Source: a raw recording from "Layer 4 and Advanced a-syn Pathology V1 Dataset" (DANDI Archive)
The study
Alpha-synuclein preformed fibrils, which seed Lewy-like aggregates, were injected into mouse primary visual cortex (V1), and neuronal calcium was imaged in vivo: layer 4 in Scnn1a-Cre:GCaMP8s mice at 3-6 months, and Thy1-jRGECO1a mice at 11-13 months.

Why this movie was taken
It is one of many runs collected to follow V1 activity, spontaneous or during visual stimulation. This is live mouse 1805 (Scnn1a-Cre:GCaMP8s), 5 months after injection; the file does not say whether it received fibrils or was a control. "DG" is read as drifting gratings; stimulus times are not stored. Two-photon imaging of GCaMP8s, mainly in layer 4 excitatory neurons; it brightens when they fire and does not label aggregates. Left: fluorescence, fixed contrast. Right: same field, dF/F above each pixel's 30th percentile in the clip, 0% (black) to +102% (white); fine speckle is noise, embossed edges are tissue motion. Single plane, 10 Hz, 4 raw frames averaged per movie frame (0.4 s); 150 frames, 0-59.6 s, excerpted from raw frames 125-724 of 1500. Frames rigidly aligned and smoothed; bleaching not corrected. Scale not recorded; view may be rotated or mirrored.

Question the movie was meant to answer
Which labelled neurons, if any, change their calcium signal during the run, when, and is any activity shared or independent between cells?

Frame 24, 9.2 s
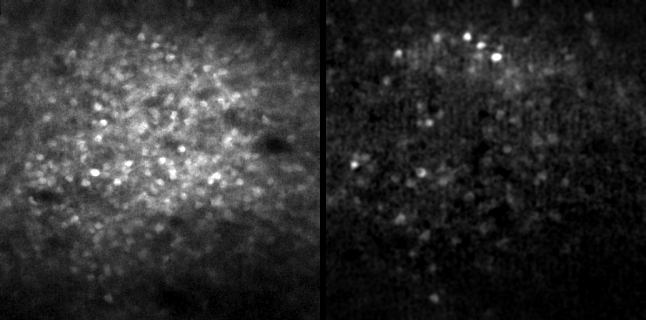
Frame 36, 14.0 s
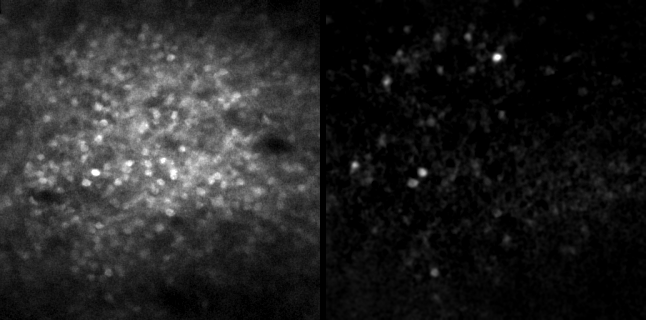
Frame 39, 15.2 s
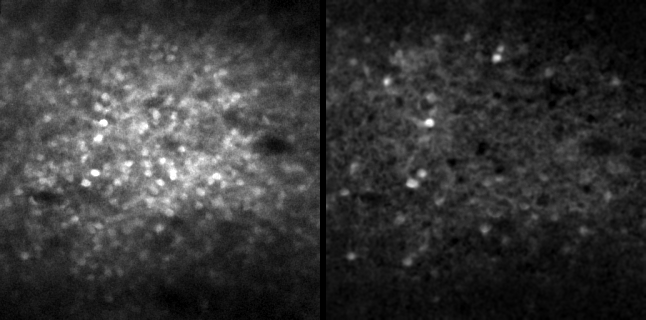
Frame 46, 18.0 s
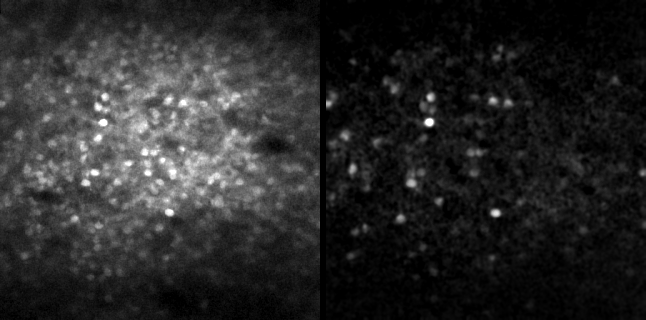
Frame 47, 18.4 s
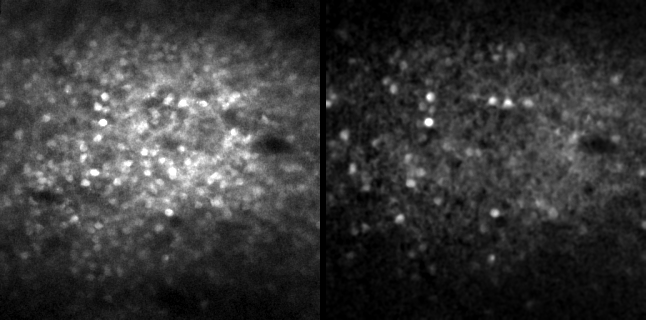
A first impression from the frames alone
Some neurons sit at or below baseline for seconds early in the clip, then become active at the same places later. A soma-sized dark spot in dF/F persists from about 9.2 to 15.2 s at the place where the small central neuron first fires near 23 s. A second persists from about 15.2 to 25.2 s where a mid-central soma is visible at 38.8, 40.8 and 42.4 s. The notes treated dark spots mostly as motion marks or quiet cells. Here they look like the same cells before a lasting upward change, while overall fluorescence was sinking. This could mean slow switching of individual neurons between a low and a raised calcium state, handing activity to new cells over tens of seconds. The main rival is slow axial drift bringing those somata into focus; a percentile baseline would also make late-active cells look dark early.

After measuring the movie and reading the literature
Dark cells were resting neurons before later firing
Two spots that looked dark in a mouse visual cortex movie are best explained as ordinary neurons at rest, made to look dark because each point was compared with its own level over a minute that included its later activity; neither cell switched on and stayed on, and one dark mark was mostly a neighbouring cell.

Missing tests come first. Focus matching needs a z-stack, reversal needs the remaining raw frames, and cause needs stimulus times and treatment; none is available.

Neurons in visual cortex fire in bouts. When a display compares each pixel with its own level over a minute, a cell that is active for much of that minute can look dark while it is merely at rest. That is the best-supported reading of these spots.

Both dark marks are real local minima. The first is misassigned for part of its life: until 15.6 s its strongest lobe belongs to a neighbour near (153,152), which had been active at the start and was active again later. The cell firing from 22 s lies about 7 px away and is the main dark spot only from 15.6 to 21.6 s. The second mark matches its later active cell at (124,163), though it drifts towards a sinking neighbour.

Neither of the two cells switched on and stayed on. The first rises from about 1.25 to 1.9 times its surroundings, falls to about 1.35 near 40 s, reaches 2.1 and ends at 1.44; the second rises from 1.4 to 2.1 and ends at 1.47. Against this reading, the lower envelope of the first rose 20% between the first and last 20 s, more than 99.6% of 233 somata; the second rose 12.5%. A small lasting change is therefore not excluded.

A simple model of constant rest plus the later observed activity reproduces the darkness (-0.051 for -0.037; +0.038 for +0.014). Fade without later activity does not (+0.091 and +0.146). Removing the fade reduces the contrast by about 60%, leaving weak dark spots. The model shows that this is sufficient, not that it is the only cause.

Dark spots do often precede activity: 21 of 40 in this movie and 82 of 200 in five others later rose by more than 30%. The percentile reference predicts that, and the windows leave more time after than before. Over all somata the link was no stronger than with shifted timing in 5 of 6 movies. Quiet-then-active cells were no commoner here than the reverse (20 and 26 of 233), and the number of active cells did not grow, so hand-over is not supported.

Focus drift remains open. Distant structure varied slowly with the first cell (r about 0.7), but resembled slight displacement rather than blur and showed nothing unusual at its onset.

The nearest opened papers concern overlap and false negatives (PMC5823956) and sliding baselines (PMC8643497). Seen: dark spots, overlap, later bouts. Inferred: rest before ordinary activity. Nothing here bears on alpha-synuclein.

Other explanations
1. Slow switching with a lasting change and hand-over: about 7%. For: A1 rises over about 3 s, stays high about 12 s, and its late floor is among the highest rises of all ROIs; 25 ROIs had floors up more than 10% against 8 down. Against: 0 of 2 cells held a step; active-then-quiet cells are as common as quiet-then-active (26 v 20 of 233); numbers active per 6 s do not grow (14,10,14,13,16,6,6,9,9,7).

2. Axial drift as main cause: about 8%, and not excluded as a contributor. For: slow structure more than 25 px away covaries with A1 (r about 0.7, shift p below 0.01; only 3% of ROIs as strong); -0.82 in the first version; 6-s images correlate 0.92 between 0-6 and 24-30 s, with >= 0.99 within 6 s. Against: the pattern resembles vertical displacement (0.4) and not blur (0.04-0.05), fast changes do not match (-0.06 to 0.07), distant change across A1's onset is typical (0.0298; others 0.021-0.037). The blur measure is a stand-in for a z-stack, with no positive control.

3. Overlapping cells: shown for A, contributing at B; modifies the main explanation.

4. Fibril effect: untestable, treatment unknown; about 1%.

5. Grating-driven bouts: plausible cause of the activity, compatible with the main explanation; untestable without stimulus times.

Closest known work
Nearest: PMC5823956 (FISSA; passages opened). Same: somatic signals mix with neuropil and overlapping somata; false negative transients can arise in processing; NMF separates sources. Differs: its negatives come from neuropil subtraction, these from a whole-clip percentile reference.
PMC8643497 (seeded alpha-synuclein, cortical calcium imaging; passages opened). Same: in vivo calcium imaging after fibril seeding; it removes slow fluctuation with a sliding 8th percentile, which this display lacks. Differs: striatal seeding, GCaMP6s, about nine months; passages read do not describe dark-then-active cells.
PMC7318612 (z-motion correction; abstract only): axial motion as an artefact; uses a reference volume, unavailable here.
PMC4987378 (spiking-state transitions in ferret visual cortex; abstract only): different signal and time scale.
Left as new: nothing established; only A1's unusually raised late floor is unexplained in detail.

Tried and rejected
Lasting step: 0 of 2 cells. Population link: observed excess of late-active somata among the darkest 10% is 0.123, null mean 0.255, p = 0.91; the measure detects 52 late-active somata, but the B ROI there was centred on the neighbour (128,163), 37% clipped, so it is not evidence about B. A count of 18 of 20 quiet-then-active cells being low again used a lenient 10th-percentile floor and is not relied on; the floor comparison in a check replaces it. Repeated frames: none (minimum difference 5.3 grey levels); lateral residuals within 0.5 px. Saturation: 6-7% of left-panel pixels near A and B; the reconstruction matches the right panel at r = 0.985. The fourth column of a check used a short late reference in which B was firing and is disregarded. My first draft gave the fade too large a role; a check shows that fade alone does not make a dark spot.

Could processing have produced it? Yes for the darkness: the percentile reference computed within a 60-s excerpt, values below zero shown as black, and smoothing that merges neighbours. Averaging four frames is unlikely to create marks lasting seconds (inference). The excerpt (600 of 1500 raw frames) hides whether the activity reverses. The later bouts appear in the left-panel fluorescence and are not produced by the reference.

